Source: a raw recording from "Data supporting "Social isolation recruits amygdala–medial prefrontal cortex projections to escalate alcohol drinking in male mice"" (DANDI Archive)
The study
The authors image neurons of the basolateral amygdala (BLA) or medial prefrontal cortex in male mice before or during social isolation, and ask how isolation and the amygdala-prefrontal pathway affect alcohol drinking and neural responses to alcohol and social contact.

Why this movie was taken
It is one of many recordings of a cued two-bottle task, here before isolation (15% alcohol versus water; trial 1 of 30, both bottles offered). Mouse Cohort16-M1-4 moves freely with a head-mounted one-photon miscope over a GRIN lens in the BLA. GCaMP7f brightens when a neuron is active. Left: background-filtered fluorescence. Right: each pixel minus its 25th percentile in this clip, a difference in raw units, not dF/F. The clip runs 0 to 59.7 s in 200 frames, about 0.3 s apart, each averaging 3 raw frames. Cue light at 9.8 s signals about a minute of access. Water licks: 24.3, 26.7-26.8, 29.9-30.9 and 40.2 s; alcohol licks: 48.0-48.9 s. No spatial scale is recorded; motion and bleaching are uncorrected, the stored movie looks band-pass filtered, and the view may be rotated or mirrored. The clip was not chosen for its content and may be uneventful.

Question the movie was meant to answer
Does fluorescence in the BLA field change during the trial, where, and does any change coincide with the cue or with licks for water or alcohol?

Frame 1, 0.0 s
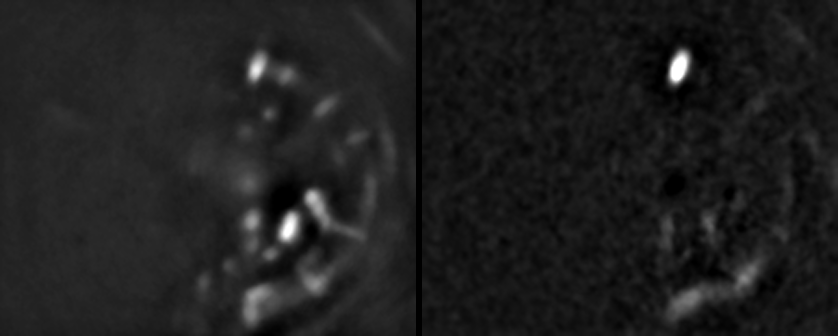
The basolateral amygdala is built mostly of excitatory principal neurons, kept sparsely active by local inhibitory interneurons. In other work, these neurons combine sensory cues with the value of outcomes and pass the result to targets including prefrontal cortex and striatum. Here they are read out with GCaMP7f: spikes let calcium in, the sensor brightens within a fraction of a second, then fades over roughly a second or longer after sustained firing. The trial asks whether a light cue, and then licking water or alcohol, recruits these cells in a mouse not yet isolated.

Nearly ten seconds before the cue, one neuron already appears strongly active: a compact, soma-like body in the upper part of the labelled cluster stands far above its own low level for this clip. This is probably ongoing firing or the tail of an earlier burst, and cannot be a response to this trial's cue or licks. The brightest body lower in the cluster shows no comparable excess, so its brightness reflects baseline calcium or sensor level rather than a current transient. A long band at the cluster's lower edge is mildly raised; its shape suggests blurred processes, a vessel border or tissue displacement as readily as one cell. Most other labelled bodies sit near baseline, consistent with sparse activity.

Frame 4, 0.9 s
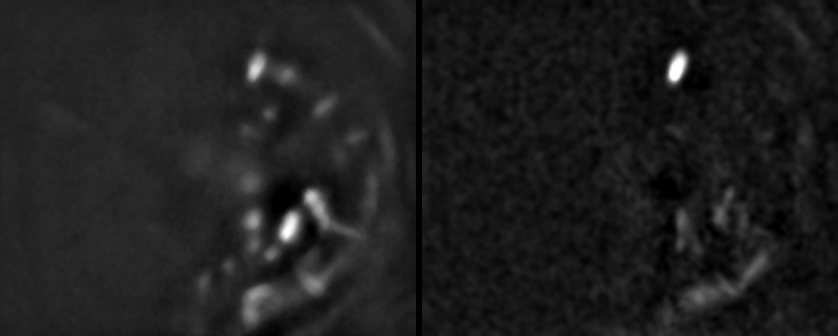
The active upper neuron is already losing calcium: almost a second on, it has lost roughly a quarter of its excess. GCaMP7f would have faded further after a single spike or a very brief burst, since its half-decay in mouse cortex is about 0.3 s (PMC10060165), so tapering spikes or slow clearance of a large calcium load fit best. Its immediate neighbour does not rise with it, which argues that the activity belongs to this one cell rather than to shared input or stray light.

Lower in the cluster no neuron clearly begins a transient. Faint streaks strengthen along the edges of several bodies at once. Cells that fire brighten across the soma, so these edge-like changes more likely reflect the brain shifting by a tiny fraction of a soma's width as the mouse moves. The long band's excess also eases slightly, without jumping with the edges, which leaves fading calcium in cells or processes there as likely as displacement. All of this still precedes the cue.

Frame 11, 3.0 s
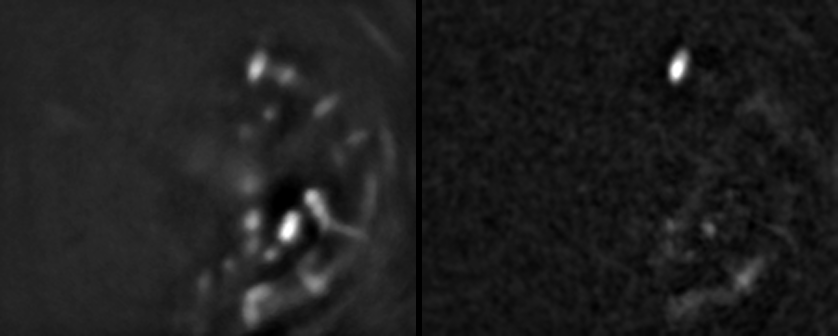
The active upper neuron loses calcium quickly until about 1.8 s, then holds nearly level to 3.0 s. A load left to clear would keep falling, so a few further spikes probably replace what is removed. The change remains confined to this cell; its close neighbour stays near baseline.

At 2.7-3.0 s the diffuse, soft-edged body above the lower group probably fires a small burst. It had been dark against its usual level, and its soma gains signal over two successive 0.3 s steps, which erases the dark patch. Such a quick rise in one rounded soma fits a modest calcium transient better than a focus change, although edge shifts in the same second add some doubt.

The edge streaks on the lower bodies weaken, strengthen together near 1.8 s, then fade. Independent neurons would rarely change in step like this, so slight tissue movement explains them. A faint spot left on the brightest body at 3.0 s is no larger than this flicker. The long band keeps fading slowly through these movements, as clearing calcium would. The cue is still almost seven seconds away.

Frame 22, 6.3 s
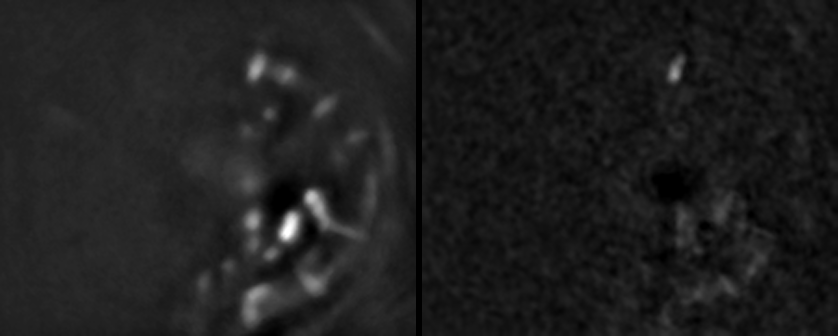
The active upper neuron keeps losing calcium, its excess falling smoothly to a small remnant over these three seconds. No step or rebound interrupts the fall, so its firing has probably wound down or stopped, leaving extrusion and buffering to restore resting calcium. The decline still looks slow for GCaMP7f, so a few late spikes cannot be ruled out.

The soft-edged diffuse body is clearing calcium too. Its signal slides back steadily after the small rise at 3.0 s and by 6.3 s is as low as before it, so its dark patch returns. The patch marks a cell near its own resting calcium, below its usual level for this clip, and need not mean active inhibition. The edge streaks wax and wane independently while it sinks, which argues against sideways movement as the cause, though slow focus drift could contribute.

The small spot on the brightest body flickers without growing and is lost by 6.3 s, arguing against a sustained transient there.

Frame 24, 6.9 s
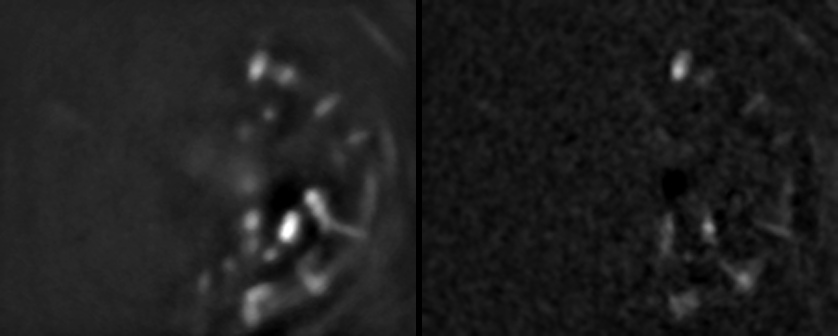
The brain most likely shifts abruptly under the lens here, by well under a tenth of a soma's width, rather than many neurons firing together. Almost nothing changes until 6.6 s. Then, within one 0.3 s step, the upper neuron, the brightest lower body, the wedge-shaped body near the long band, a thin process and the curved outer rim all gain signal. A shared synaptic input could drive several somata at once, but would not explain why the non-cellular-looking rim changes with them, or why bodies and rim are displaced together.

The upper neuron's regained excess now fills more of its soma, so a small renewed burst is possible on top of the shift. Its close neighbour gains only a faint edge, as displacement would produce. The diffuse body's dark patch loses some of its margin in the same step, but its soma stays as dim as before, so its calcium has not changed. The cue is still about three seconds away.

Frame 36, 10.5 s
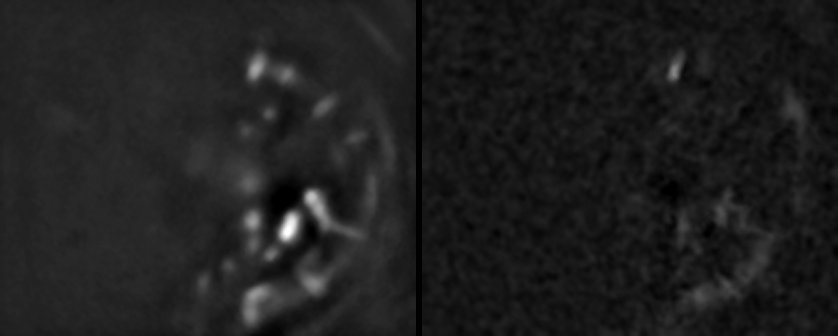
A previously quiet neuron near the outer rim probably fires just before the cue. Its soma begins to brighten at 8.4 s and peaks at 8.7 s, with tapering extensions that look like dendrites; by 10.5 s it has lost about half its excess. That is the fast rise and slower decay expected of a GCaMP7f transient. The lower edge streaks do not surge with it, so movement alone explains it poorly.

The soft-edged diffuse body fires as well, slightly earlier: its signal jumps at 7.2-7.5 s, clearing its dark patch, then sinks slowly, so the patch is creeping back by 9.6-10.5 s. The upper neuron brightens again by 8.1 s across its soma, without its neighbour. This supports renewed spiking and corrects the earlier view that its firing had wound down. Its calcium then falls through the cue to a thin remnant at 10.5 s.

The long band and wedge-shaped body brighten modestly between 9.3 and 10.5 s. This rise starts just before the cue and comes with edge changes from a small tissue shift, so it cannot be called a cue response. No other neuron is clearly recruited in the first 0.7 s after the cue.

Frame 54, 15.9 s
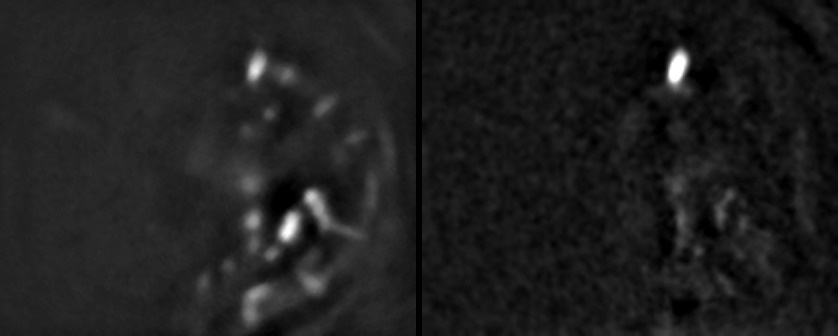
The upper neuron fires in two separate bursts after the cue. Its calcium climbs from about 11.4 s to a peak near 12.0 s, falls over the next three seconds, then jumps between 15.0 and 15.9 s to a much higher level that fills the soma. The fast second rise followed a slow decay, and its size suggests more spikes, or spikes packed closer together. The close neighbour does not brighten; the dark edge on its side is probably the filter's undershoot beside a bright cell, not inhibition.

The soft-edged diffuse body also fires twice. Its dark patch deepens as calcium clears, then vanishes in a quick rise at 13.5-13.8 s, and a second rise at 15.6-15.9 s coincides with the upper cell's large burst. A shared drive could have reached both cells, although the lower edges shift in that step too.

The first upper burst begins within about 1.6 s of the cue, but this cell also fired repeatedly before it, so a cue response cannot be separated from ongoing bursting. Licking cannot explain any of these events, since the first lick is more than eight seconds away. The rim cell has lost most of its calcium by 12.3 s and is at baseline by about 14 s.

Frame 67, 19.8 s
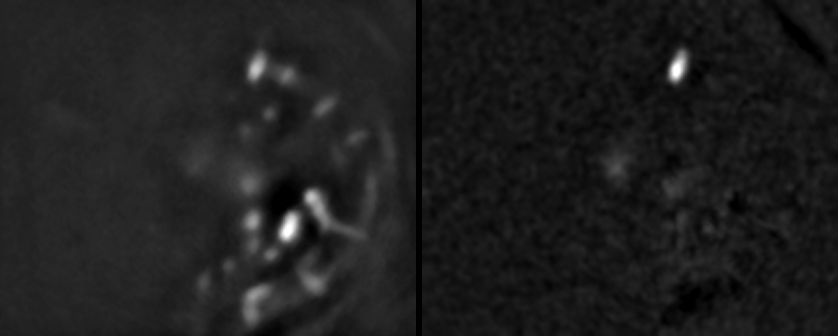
Another, blurred neuron probably fires here, at the cluster's edge facing the mostly unlabelled tissue. A soft patch is absent at 17.1 s, starts near 17.4-17.7 s, is strongest around 18.6-19.2 s and is weaker by 19.8 s, which fits a calcium transient with slow clearance. Its diffuse outline suggests a soma above or below the focal plane, or several overlapping processes. The patch holds at 19.2 s while the lower streaks weaken, so shared tissue movement explains it poorly.

The upper neuron's large calcium load falls gradually, interrupted by a small step up at 18.9 s that suggests a few more spikes; it still fills much of the soma at 19.8 s. The soft-edged body is beginning a new rise in the last frame.

The blurred cell's transient begins almost eight seconds after the cue and more than six before the first lick. It is therefore not tightly locked to either, although approach or other unrecorded behaviour could drive it. The cells' different time courses here suggest sparse, separate activity rather than field-wide recruitment.

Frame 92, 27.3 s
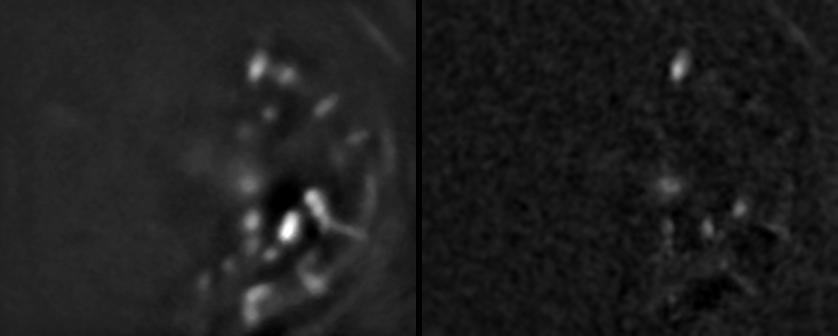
A compact spot within the elongated neuron switches on at the first water lick, the closest match to drinking so far. It is at baseline through 24.3 s, the time of the lick, jumps in the next 0.3 s frame and stays raised through 27.3 s. Little else changes in that step, so tissue movement explains it poorly, and spiking in this cell, or in a small one overlapping it, is likely. With one onset, chance or another action at the spout remains possible.

The soft-edged third neuron begins a strong rise earlier, at 19.8 s, and fills its rounded soma by 21.0 s, more than three seconds before the lick. It sags, then jumps again at 23.7-24.0 s, as the upper neuron does at 23.7 s. Both cells therefore fire about 0.6 s before the lick, when approach to the spout is a more plausible cause than water. A faint straight process leads from the third cell toward the rim then, perhaps its dendrite, and a streak beyond the rim brightens gradually from 22.5 s; the streak could be a neuronal process or a vessel.

The blurred neuron returns close to baseline. By 26.1 s paired bright and dark edges around the lower bodies show a small tissue shift.

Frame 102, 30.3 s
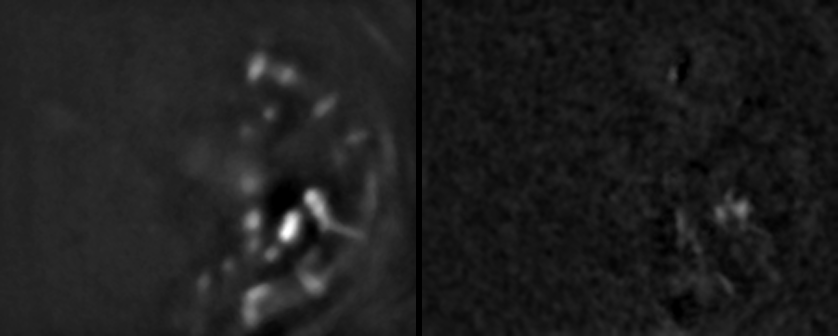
The elongated neuron's spot stays active between the water licks. Its signal remains above its pre-lick level throughout, still standing out at 28.2 s when most surrounding streaks are weak, and strengthens again at 30.0-30.3 s as the 29.9 s bout begins. Tissue edges change in that same step, so only part of this second rise can be credited to calcium, but the sustained elevation is hard to explain by movement.

The upper neuron and the soft-edged third neuron finish clearing their calcium without visible new bursts. The third cell's patch fades and is lost by 30.3 s. The upper cell's excess falls most from 28.2 s onward and ends as a thin bright edge beside a dark one, so it is near its clip baseline and slightly displaced. Both declines begin before the bout, so licking did not start them.

The brightest body's spot vanishes at 27.9 s, returns at 28.8 s with the process, rim and the upper cell's neighbour, then vanishes again at 30.3 s. This reversible switching fits tissue movement, which head or jaw motion may drive.

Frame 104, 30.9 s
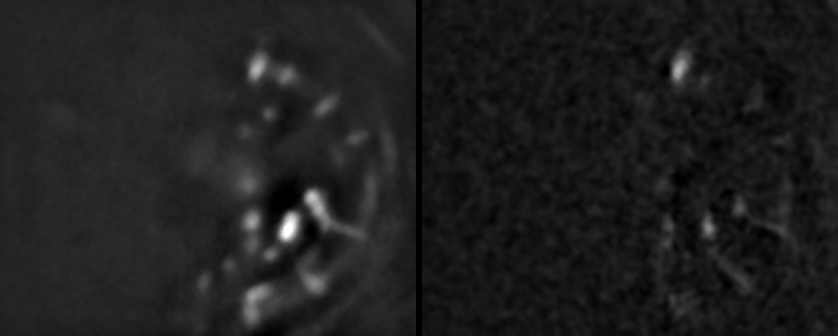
The upper neuron most likely fires a new burst late in the water bout. Near baseline at 30.3 and 30.6 s, its calcium signal jumps within one 0.3 s step to fill the soma at 30.9 s, as a GCaMP7f rise to closely packed spikes would. Its neighbour gains only a faint trace.

The tissue also shifts in that step: the brightest body, the thin process and the outer rim gain narrow edges together. Displacement may therefore inflate the upper cell's jump, though its broader, stronger gain is hard to explain by movement alone.

The elongated neuron's spot dims from its level at 30.3 s while its process strengthens. Opposite changes within one cell show that displacement shapes this step, but the spot remains above its level before the first lick, so its earlier activity is fading rather than disproved.

The upper cell's burst appears about 0.7-1.0 s after bout onset, so water contact or licking could have contributed. However, this cell burst repeatedly without licking, so coincidence remains plausible. The soft-edged third neuron stays quiet, and no field-wide recruitment is visible.

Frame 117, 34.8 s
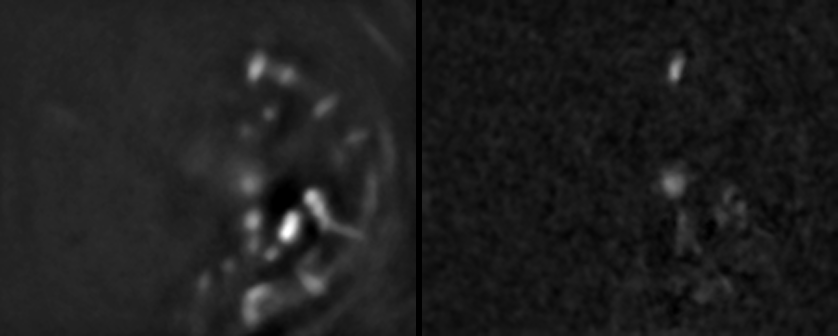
The upper neuron and the soft-edged third neuron both fire strongly around the end of the water bout, one after the other. The upper cell's calcium keeps climbing to a peak near 31.5-32.1 s, then falls steadily. This continued rise as the lower edges weaken confirms a real burst at 30.9 s rather than displacement. A faint curved process below it shows at 31.5 s, perhaps a dendrite.

The third neuron is quiet at 30.9 s, starts to rise at 31.2-31.5 s and is brightest near 32.7 s, still filling its rounded soma at 34.8 s. The rise lasts over a second, suggesting a spike train rather than one brief burst.

The third cell starts just after licking stops, so swallowing, taste after-effects or leaving the spout are as plausible as water contact. Both cells also rose just before the 24.3 s lick and have fired without licking, so a water response remains only suggestive.

The elongated neuron's spot is winding down. It stays weakly raised after the bout, brightens briefly near 33.3 s, then breaks into fragments by 34.8 s, when shifting tissue makes any remaining signal hard to judge.

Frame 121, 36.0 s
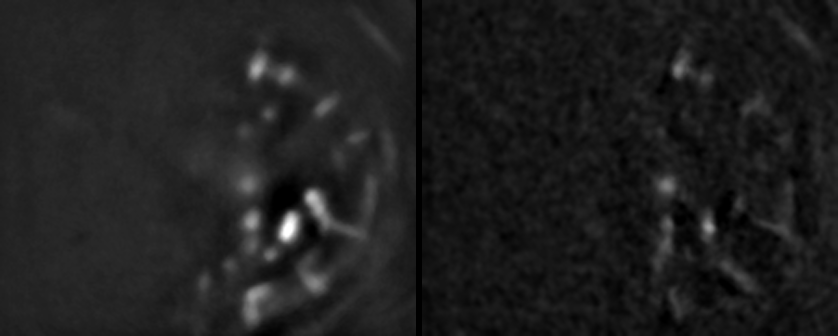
The upper neuron and the soft-edged third neuron are clearing the calcium from their bursts around the water bout, with no convincing new firing. The third cell's signal shrinks slowly but still fills part of its rounded soma at 36.0 s, about three seconds after its peak. That is slow for GCaMP7f after one brief burst, so a few trailing spikes are possible. The upper cell's excess narrows through 35.7 s; its broader shape at 36.0 s comes with a trace on its neighbour, so it is not good evidence of renewed spiking.

The brain probably shifts twice under the lens. At 35.1 s the brightest body, the thin process, the wedge-shaped body's edge and the rim gain signal together, nearly all lose it by 35.4 s, then regain almost the same pattern at 36.0 s. Calcium would not usually clear from so many structures within 0.3 s. No licks are recorded here, so this movement does not require licking; head turning or walking could cause it.

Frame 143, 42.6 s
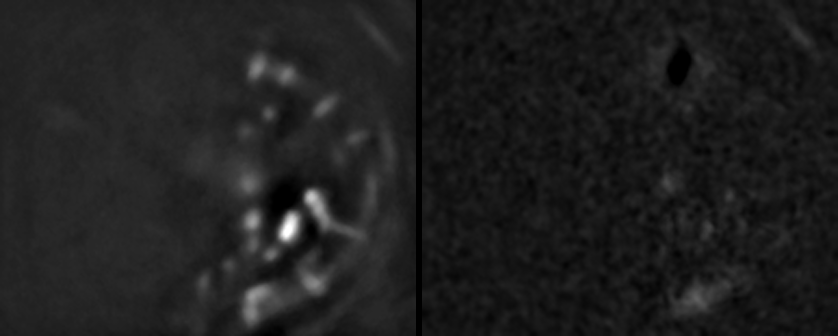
Cells or processes in the long band probably become active as the upper neuron falls quiet. The band's signal is flat until 39.9 s, starts rising in the frame of the 40.2 s lick and climbs to 42.6 s along one elongated patch. It outlasts the fading edge streaks and keeps one fixed shape, so calcium fits better than displacement or a vessel border, though local focus drift remains possible. One lick cannot establish cause.

The upper neuron drifts into its quietest state so far. Its signal has fallen smoothly for about ten seconds without a new burst; by 40.5 s its whole soma lies below its usual level, where it stays, while its neighbour barely changes. Nothing drops abruptly at the lick. Its earlier "baseline" was therefore probably not true rest, because frequent bursting kept calcium raised. A simple pause in firing is enough to explain this; reduced drive or inhibition could cause the pause.

The soft-edged third neuron probably fires a small burst at 39.3-39.6 s, before the lick. Tissue edges shift at the same moment and may inflate it, but its signal then decays slowly while they persist, as calcium would. The elongated neuron's spot does not respond to this lick.

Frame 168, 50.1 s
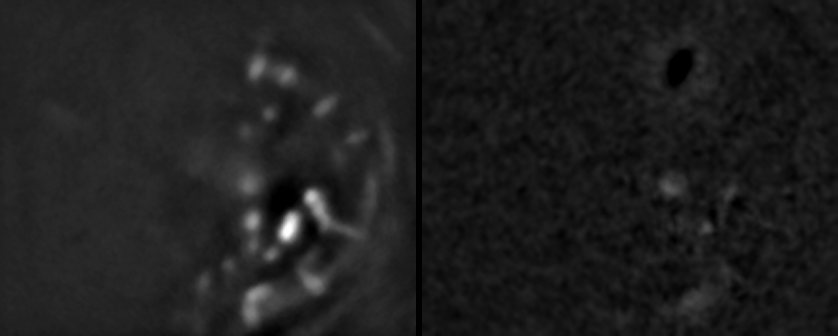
The soft-edged third neuron and the long band both become more active shortly before alcohol licking. The third cell's calcium jumps at 46.8-47.1 s, about a second before the first lick at 48.0 s, then decays through the bout; it also fired a smaller burst at 43.8-44.1 s. The band fades until 46.8 s, then climbs from about 47.1 s to a plateau at 48.0-49.2 s. Approach to the spout could drive these rises better than taste could. Edge streaks and dark spots at 47.7 s show that tissue movement contributes, but the band's rise is smooth and keeps the elongated shape it had near 42 s, which supports activity there.

The upper neuron stays largely silent through the alcohol bout. One small burst interrupts its quiet spell at 45.0-45.3 s, lifting the soma back toward its usual level; the signal then sinks again and is still low at 50.1 s, over a second after the last lick. It burst around the main water bout, but its quiet state began before alcohol contact, so this is not evidence that alcohol suppressed it.

The elongated neuron's spot, raised around the earlier water licks, stays at baseline. No field-wide recruitment accompanies alcohol.

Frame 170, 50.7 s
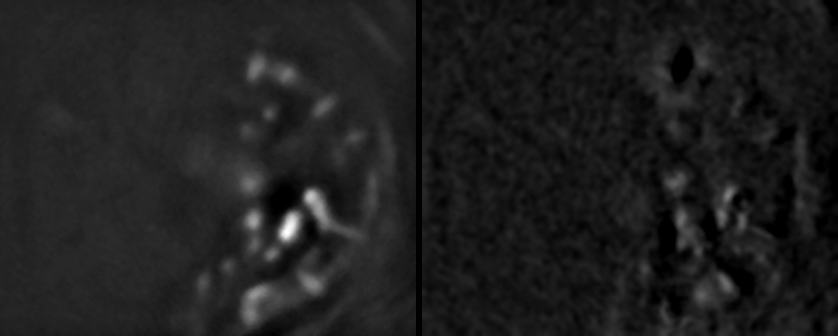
The brain most likely shifts abruptly under the lens, with no clear sign of neurons firing together. Within one 0.3 s step, the column of small bodies, the brightest body, the elongated neuron, the wedge-shaped body and the outer rim all gain bright edges beside dark ones, and the pattern persists at 50.7 s. A synchronous burst should fill somata without carving dark flanks, and would not explain the rim. The bright edges do not all lie on the same side, so slight rotation, tilt or local deformation probably accompanies any sideways movement. The shift comes about 1.5 s after the last alcohol lick; leaving the spout or turning the head could cause it.

The upper neuron's calcium stays low, although its dark core narrows slightly with the displacement. The soft-edged third neuron still holds raised calcium; its patch becomes smaller and notched by 50.7 s, but its mean signal barely changes, so this is mostly displacement. The middle of the long band also holds nearly steady, although its edges follow the movement. None of this supports a delayed alcohol response.

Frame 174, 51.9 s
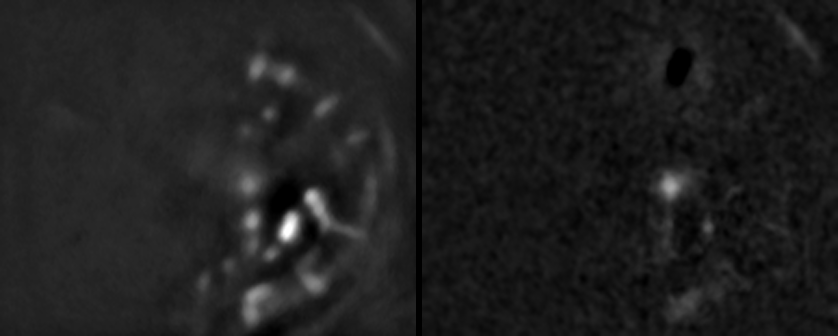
The soft-edged third neuron most likely fires a fresh burst about two seconds after the last alcohol lick. Its calcium signal starts as a small, notched patch at 50.7 s, grows at 51.0 s, fills the rounded soma by 51.3-51.6 s and remains strong at 51.9 s. The tissue displacement stays nearly constant during this rise, then largely reverses by 51.9 s as the paired edges around the other bodies collapse. The third cell's signal survives that reversal, so movement cannot account for it, and the smaller patch at 50.7 s was at least partly displacement.

This cell also fired just after the main water bout and before alcohol licking. Leaving the spout or another post-drinking action therefore fits as well as alcohol taste, and chance remains possible.

The upper neuron stays well below its usual level, so the two cells are again uncoupled. A faint patch persists in the long band after realignment, leaving weak activity there possible. No field-wide recruitment appears.

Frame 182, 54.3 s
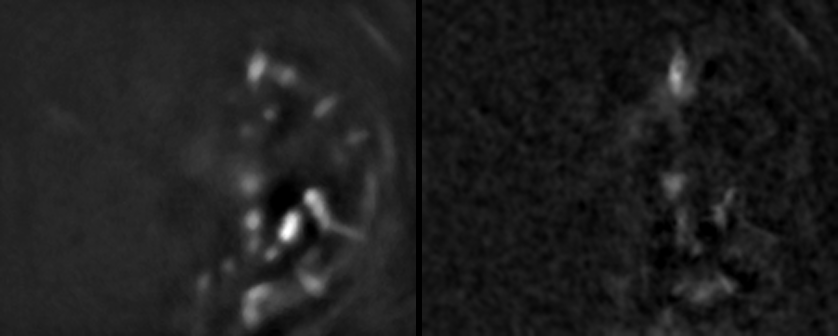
The upper neuron breaks its long quiet spell with an abrupt burst. Its soma stays well below its usual level through 53.4 s, partly recovers by 54.0 s, then rises above it by 54.3 s, as closely packed spikes would drive GCaMP7f. The lower cells' edge streaks strengthen by 54.0 s but change little in that last step, so movement alone is unlikely, though it may shape the narrow bright core. The faint glow extending below the soma could be calcium in a dendrite or out-of-focus light. This return argues that the earlier silence was a reversible pause, not bleaching or lasting loss of focus.

The burst comes over five seconds after the last alcohol lick, too late to tie to taste. Meanwhile the soft-edged third neuron slowly clears its calcium, with no new burst, so the two cells remain uncoupled. The long band's patch is cut by dark spots from the shift, but its middle holds a steady signal, so modest lasting activity there remains plausible.

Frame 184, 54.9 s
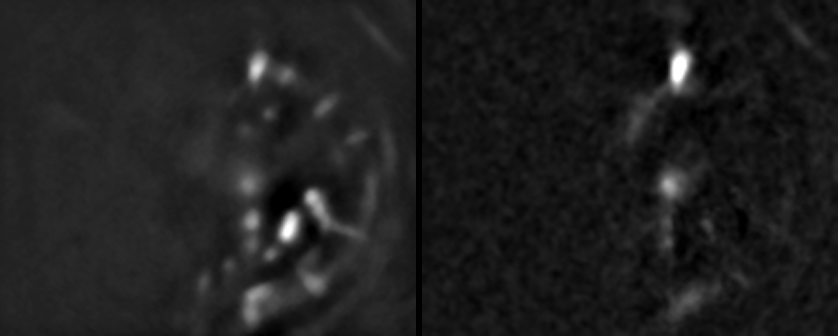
The upper neuron turns its renewed firing into one of its strongest bursts, and the soft-edged third neuron now rises with it. The upper cell's signal climbs by similar steps at 54.6 and 54.9 s, the second as the lower edge streaks collapse, so calcium influx from closely packed spikes explains it better than displacement. A curved, tapering process runs from near its base toward the mostly unlabelled tissue, sharpening the faint glow seen at 54.3 s. The same path brightened more faintly with two earlier bursts of this cell, near 15.9 and 31.5 s, which favours calcium in its dendrite over plain stray light, though an overlapping neighbour's process is possible.

The third cell's patch grows by 54.6 s and fills the rounded soma by 54.9 s, so its decay has been interrupted by probable new spikes. The two cells also jumped together near 15.9 and 23.7-24.0 s, so shared input, perhaps tied to movement or arousal, is now more plausible, although each also fires alone. The long band's patch survives the realignment, which supports weak activity there. Alcohol licking ended over five seconds earlier, so a direct taste response remains unlikely.

